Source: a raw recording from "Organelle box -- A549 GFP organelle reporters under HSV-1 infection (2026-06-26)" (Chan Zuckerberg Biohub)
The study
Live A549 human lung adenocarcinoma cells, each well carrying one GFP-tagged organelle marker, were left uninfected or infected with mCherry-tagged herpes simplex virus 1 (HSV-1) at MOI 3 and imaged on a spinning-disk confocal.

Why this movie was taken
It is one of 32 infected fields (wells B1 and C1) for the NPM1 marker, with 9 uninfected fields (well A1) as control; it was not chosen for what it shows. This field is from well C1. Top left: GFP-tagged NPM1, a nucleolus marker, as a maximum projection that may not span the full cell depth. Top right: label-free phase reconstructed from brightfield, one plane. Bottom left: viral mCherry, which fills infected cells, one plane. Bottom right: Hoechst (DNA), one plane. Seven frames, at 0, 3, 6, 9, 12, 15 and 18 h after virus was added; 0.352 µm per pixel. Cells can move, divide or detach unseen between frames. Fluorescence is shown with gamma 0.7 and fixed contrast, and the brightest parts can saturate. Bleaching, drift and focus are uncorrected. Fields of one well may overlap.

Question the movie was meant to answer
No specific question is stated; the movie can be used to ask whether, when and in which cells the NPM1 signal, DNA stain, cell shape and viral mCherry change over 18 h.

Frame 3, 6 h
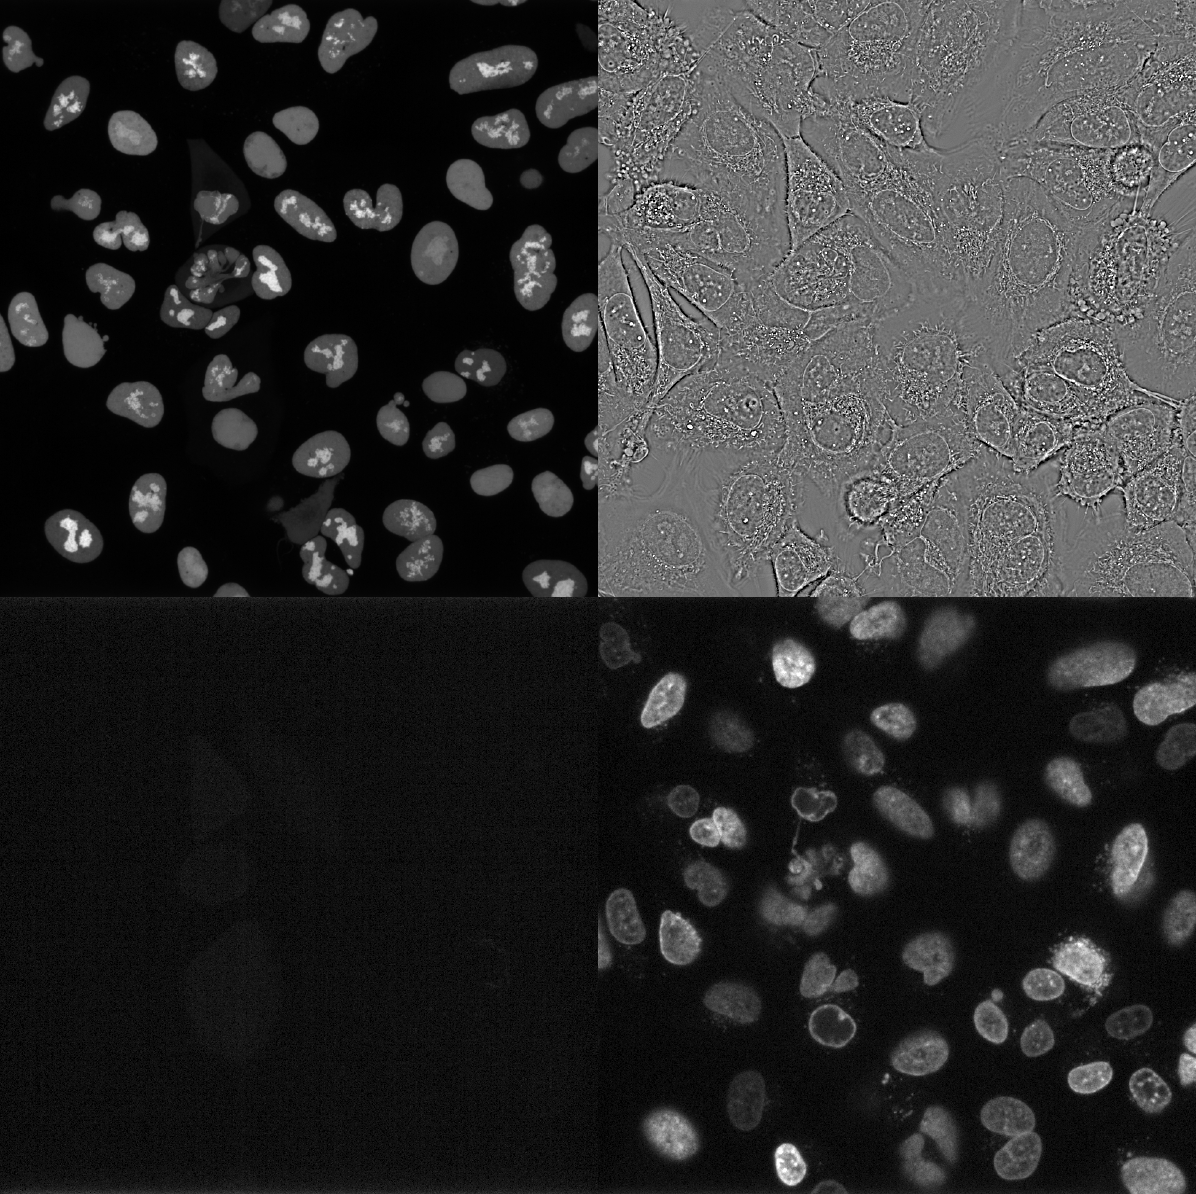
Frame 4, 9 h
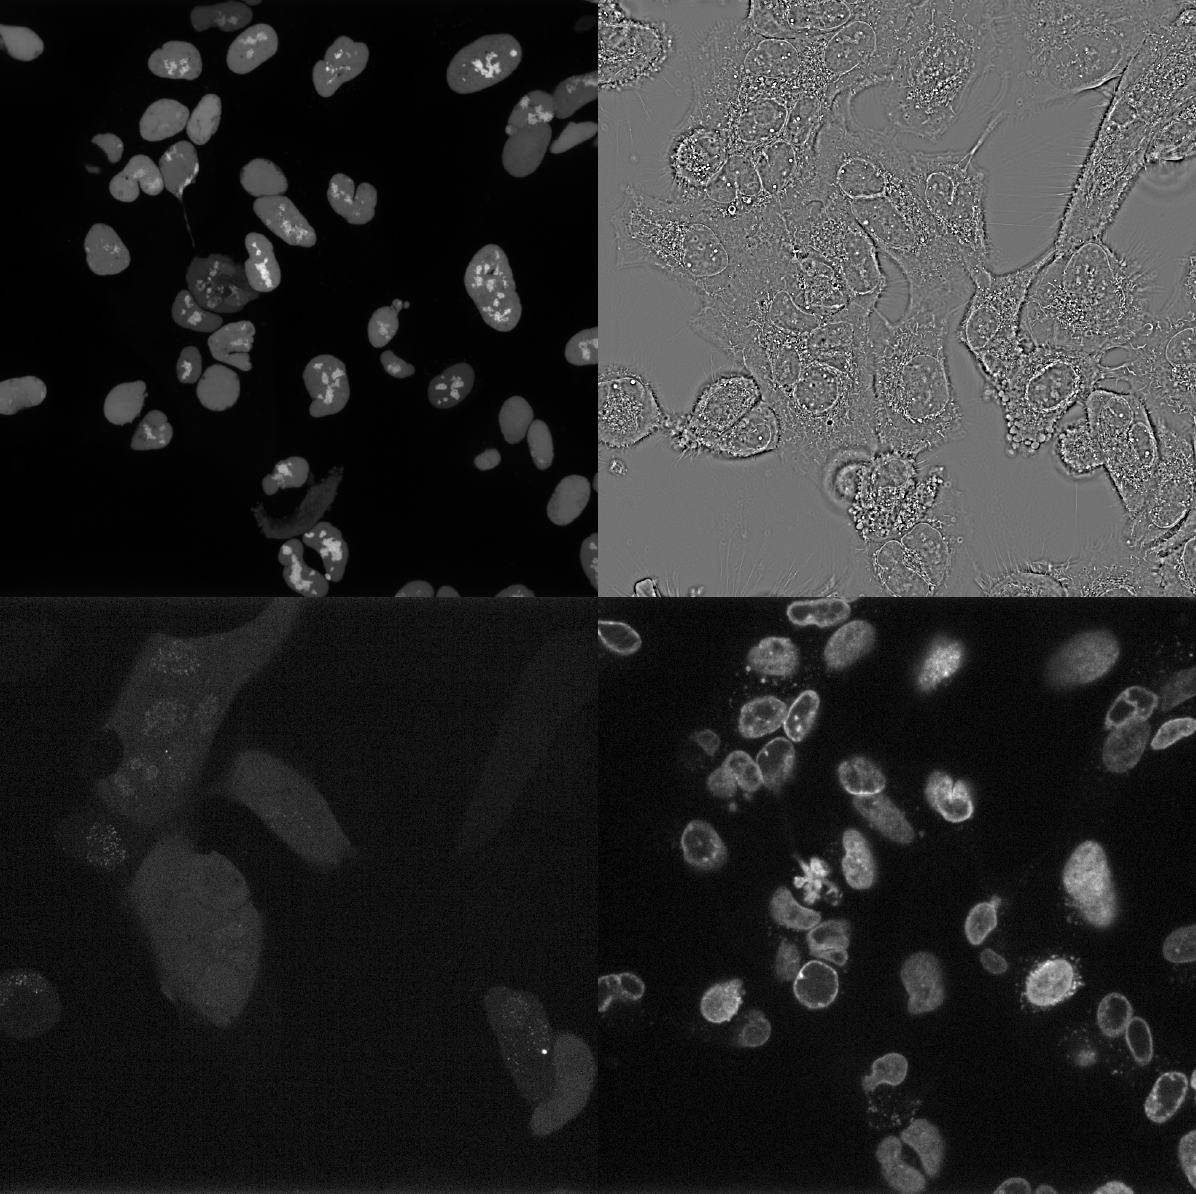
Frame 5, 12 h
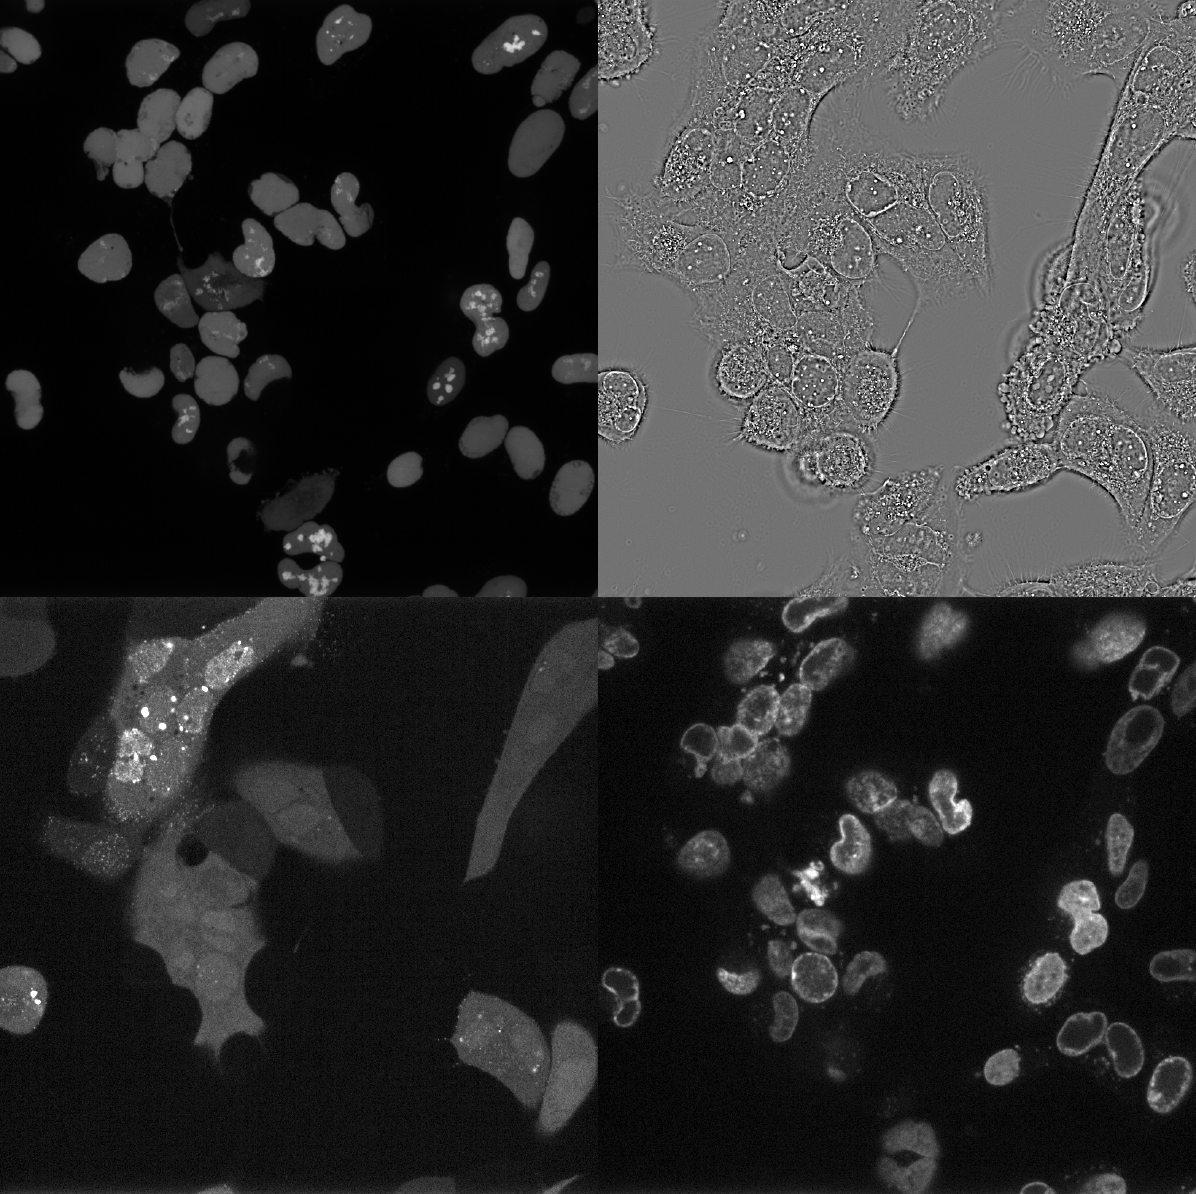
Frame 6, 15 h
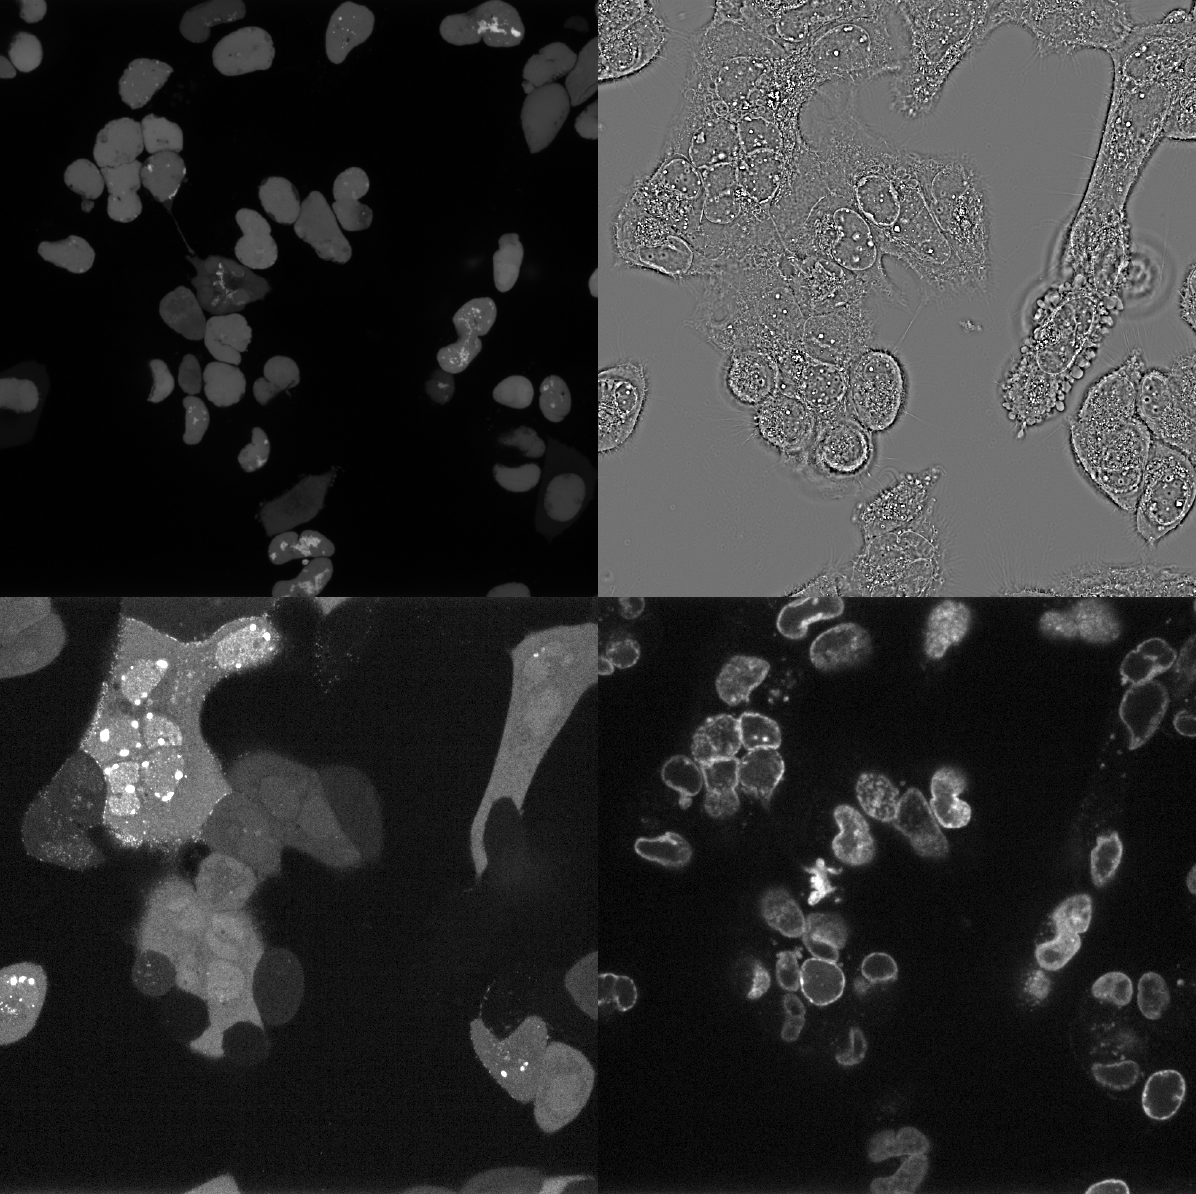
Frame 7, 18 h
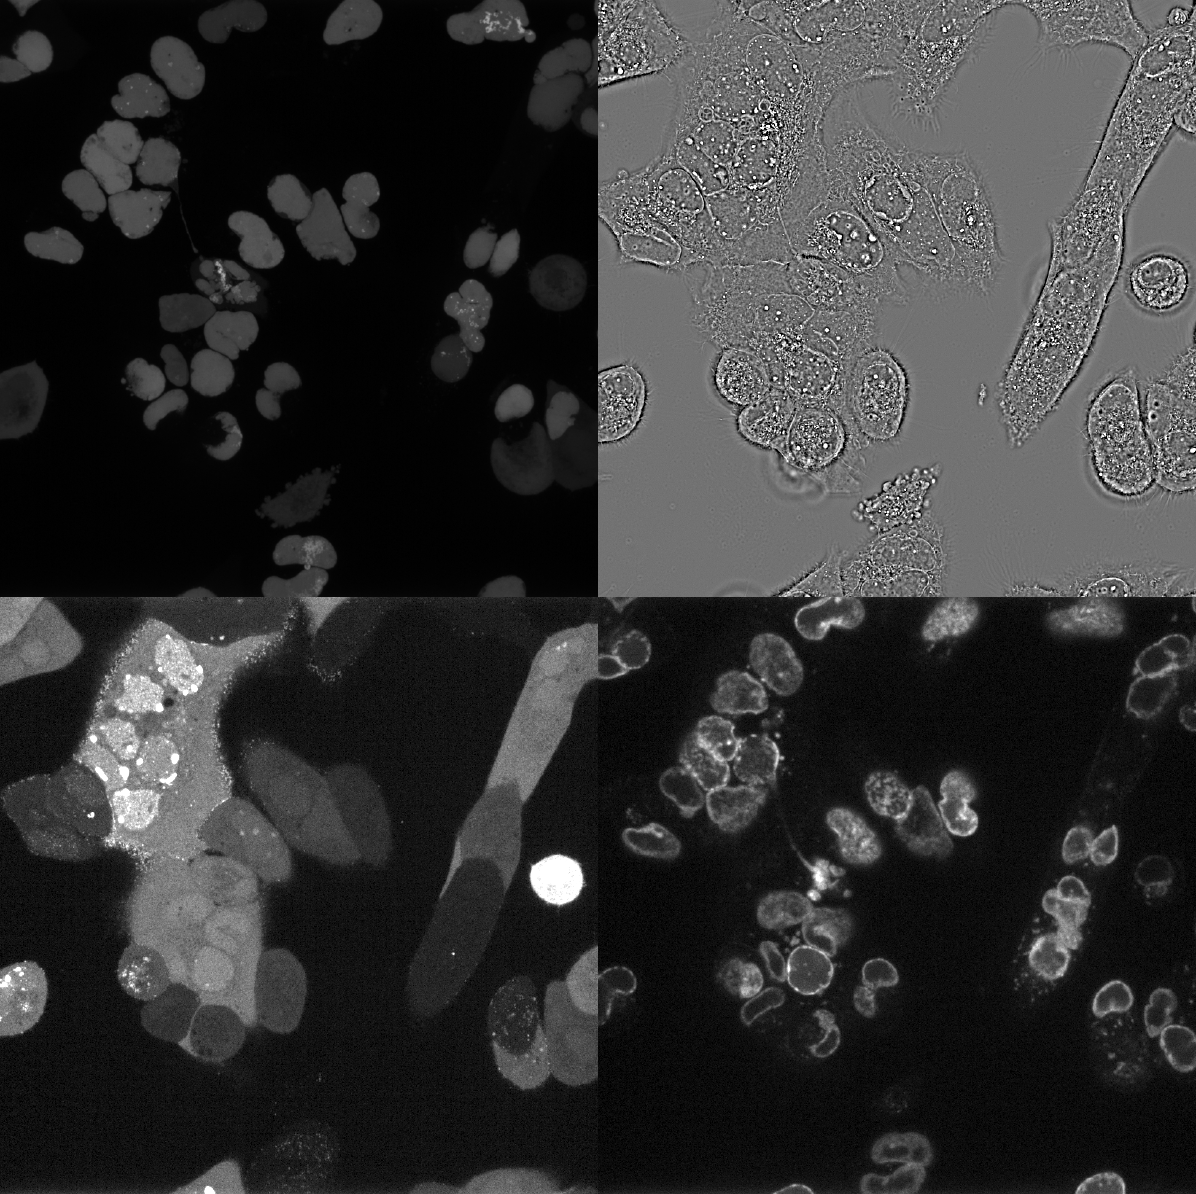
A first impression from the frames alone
Two kinds of infected cell: grainy nuclear mCherry and smooth mCherry, not explained by total brightness. At 9 h several dim outlines already have clear mCherry grains inside their nuclei, while an adjacent cell of equal or greater brightness is smooth. The difference persists: by 12-18 h the first group has dense nuclear grains and large bodies, while the elongated cell and the smooth neighbour brighten with few or none. If grains mark assembly of a tagged viral protein, the smooth cells may be stalled before assembly, may carry virus that makes free or cleaved mCherry, or may have received soluble mCherry by fusion. A simple early-to-late series predicts that grains rise with total mCherry, which is not what these cells show. The identity of the tagged protein is not given.

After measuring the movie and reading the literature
Equally bright infected cells: some grainy, some smooth
In cells infected with a red-tagged herpes virus, the red signal forms grains in some nuclei and stays smooth in others that are just as bright, so the amount of red alone does not settle whether grains form, although the two become linked later and some smooth nuclei turn grainy.

Herpes simplex virus builds its capsids in the nucleus. Here the virus carries mCherry on an unnamed product. The first reader saw grainy and smooth infected cells that total brightness did not explain. The cause cannot be tested here: there are no mCherry z-stacks, capsid stains or sequenced stock, and the record does not name the tag.

The observation holds. Of 98 strongly textured nucleus-frames in four infected fields, 80 had a weakly textured nucleus at least as bright in the same field and frame. These repeat the same nuclei over time, so they are not 98 cells. In the main movie at 9 h, five of six granular-group nuclei score 5.8-9.2 at brightness 0.058-0.071; lower multinucleate nuclei, equally bright, score 2.3-4.8. At 18 h the lower nuclei are about five times brighter than those granular nuclei were at 9 h, yet relatively smoother (0.08-0.25 against 0.53-0.82).

Brightness is not irrelevant. Its correlation with relative texture grows from 0.08 at 9 h to 0.43 at 18 h, and strong nuclei are brighter at 18 h (p 0.039). The granular group also ends brightest. One nucleus of the smooth neighbour was spotted at 9 h, the elongated cell gains bodies, 24 of 95 linked smooth observations turned grainy, and 11 of 49 grainy ones turned smooth. Intermediates exist, so two fixed kinds of cell are not shown.

Poor focus does not explain it: DNA sharpness matches and pasted grain texture was detected in 30 of 30 tests. Single-plane mCherry could still miss bodies above or below; the NPM1 projection was not used for mCherry texture. Saturation does not create the effect, since the main count includes saturated nuclei.

Grainy nuclei hold more mCherry relative to nearby cytoplasm (1.36-1.59 against 1.16-1.21). Tagged VP26 needs partners to enter the nucleus and forms single, grainy and aggregated patterns. I therefore favour a VP26-like fusion whose gathering varies between cells beyond its amount (about 45%). A single noisy time course (25%) is close, supported by the late correlation and by nucleoli persisting in some lower-cell nuclei. Altered reporter virus is next (20%).

The nearest paper opened, PMC3432071, already shows grainy and aggregated nuclei. PMC12153267 ties nucleocapsid maturation to a late-protein threshold. What is left as new is the brightness-matched comparison in live cells: reporter amount alone is an incomplete guide to nuclear pattern.

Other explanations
1. One early-to-late series with noisy onset, about 25%. For: the rising correlation, smooth-to-grainy conversion, and retained nucleoli in some lower-cell nuclei. Against: no correlation at 9 h, dim nuclei already grainy (0.031, 0.038; z 20, 13), and 23 of 28 strong nuclei at 18 h still have an equally bright or brighter weak nucleus.
2. Mixed virus stock or altered reporter (free, truncated or cleaved mCherry), about 20%. For: smooth cells fill nucleus and cytoplasm nearly evenly (ratio 1.16-1.21); the state usually persists to the next frame. VP26-tagged viruses can revert to non-fluorescent, but that is loss, not smooth signal. Against: some smooth nuclei later turn grainy. No sequence or plaque data; cannot be tested here.
3. Soluble mCherry received by fusion, about 5%. For: multinucleate cells. Against: apparently single rounded cells can be smooth (by eye). Fusion was not followed.
4. Focus, single plane or saturation, about 5%. Against: sharpness match, pasted-grain test, result kept with saturated nuclei included. Grains or bodies outside the plane cannot be excluded without z-stacks.

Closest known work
Nearest: PMC3432071 (opened in part): tagged HSV-1 VP26 in Vero cells, nuclei sorted into none, single, grainy and aggregate at 4-12 h; aggregates depend on tag, cell type and time; VP26 needs partners for nuclear import. Same: grains and large nuclear bodies, coexisting classes. Differs: fixed time points, unknown tag here. Left as new: comparison of texture at matched reporter brightness in live cells.
PMC12153267 (opened in part): Venus-Us11 HSV-1 in HeLa; nucleocapsid maturation and progeny only above a late-protein threshold. Same: cell-to-cell variation in assembly. Differs: reports control by late-protein level, whereas here texture varies at equal reporter level.
PMC4664988 (opened in part): review; VP26 fusions, assemblons as likely dead-end aggregates, variable incorporation. Differs: no brightness-matched smooth and grainy cells in the passages read.
PMC6570482 (opened in part): HSV-1 single-cell heterogeneity, including abortive cells with diffuse ICP4. Differs: an immediate-early protein.
PMC5977239 (opened in part): VP26-mNeonGreen HSV-2; no aggregates; earlier fusions revert to non-fluorescent. Differs: loss of signal, not smooth signal.

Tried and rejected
Tests needed but not possible here: mCherry z-stacks, capsid (VP5) and scaffold staining, tag identity, plaque-purified stock sequencing, and lineage of fusions.
Two discrete populations: two log-z components beat one (BIC -28 vs 244), but a skewed single distribution would do the same and 7-13 nuclei per frame lie between the cut-offs; not claimed.
Equal medians at all times depended on dropping saturated nuclei; with them included, strong nuclei are brighter at 18 h, so that claim was dropped.
The statement that smooth cells brighten as strongly as grainy ones was wrong (about 5x vs 10x) and was dropped.
Pooled NPM1 dispersal, Hoechst rim and Hoechst sharpness did not separate the groups. A first noise-fit script failed and another stopped on a formatting error. Small-patch injection was weak. Searches for smooth versus grainy reporter variants found no match.

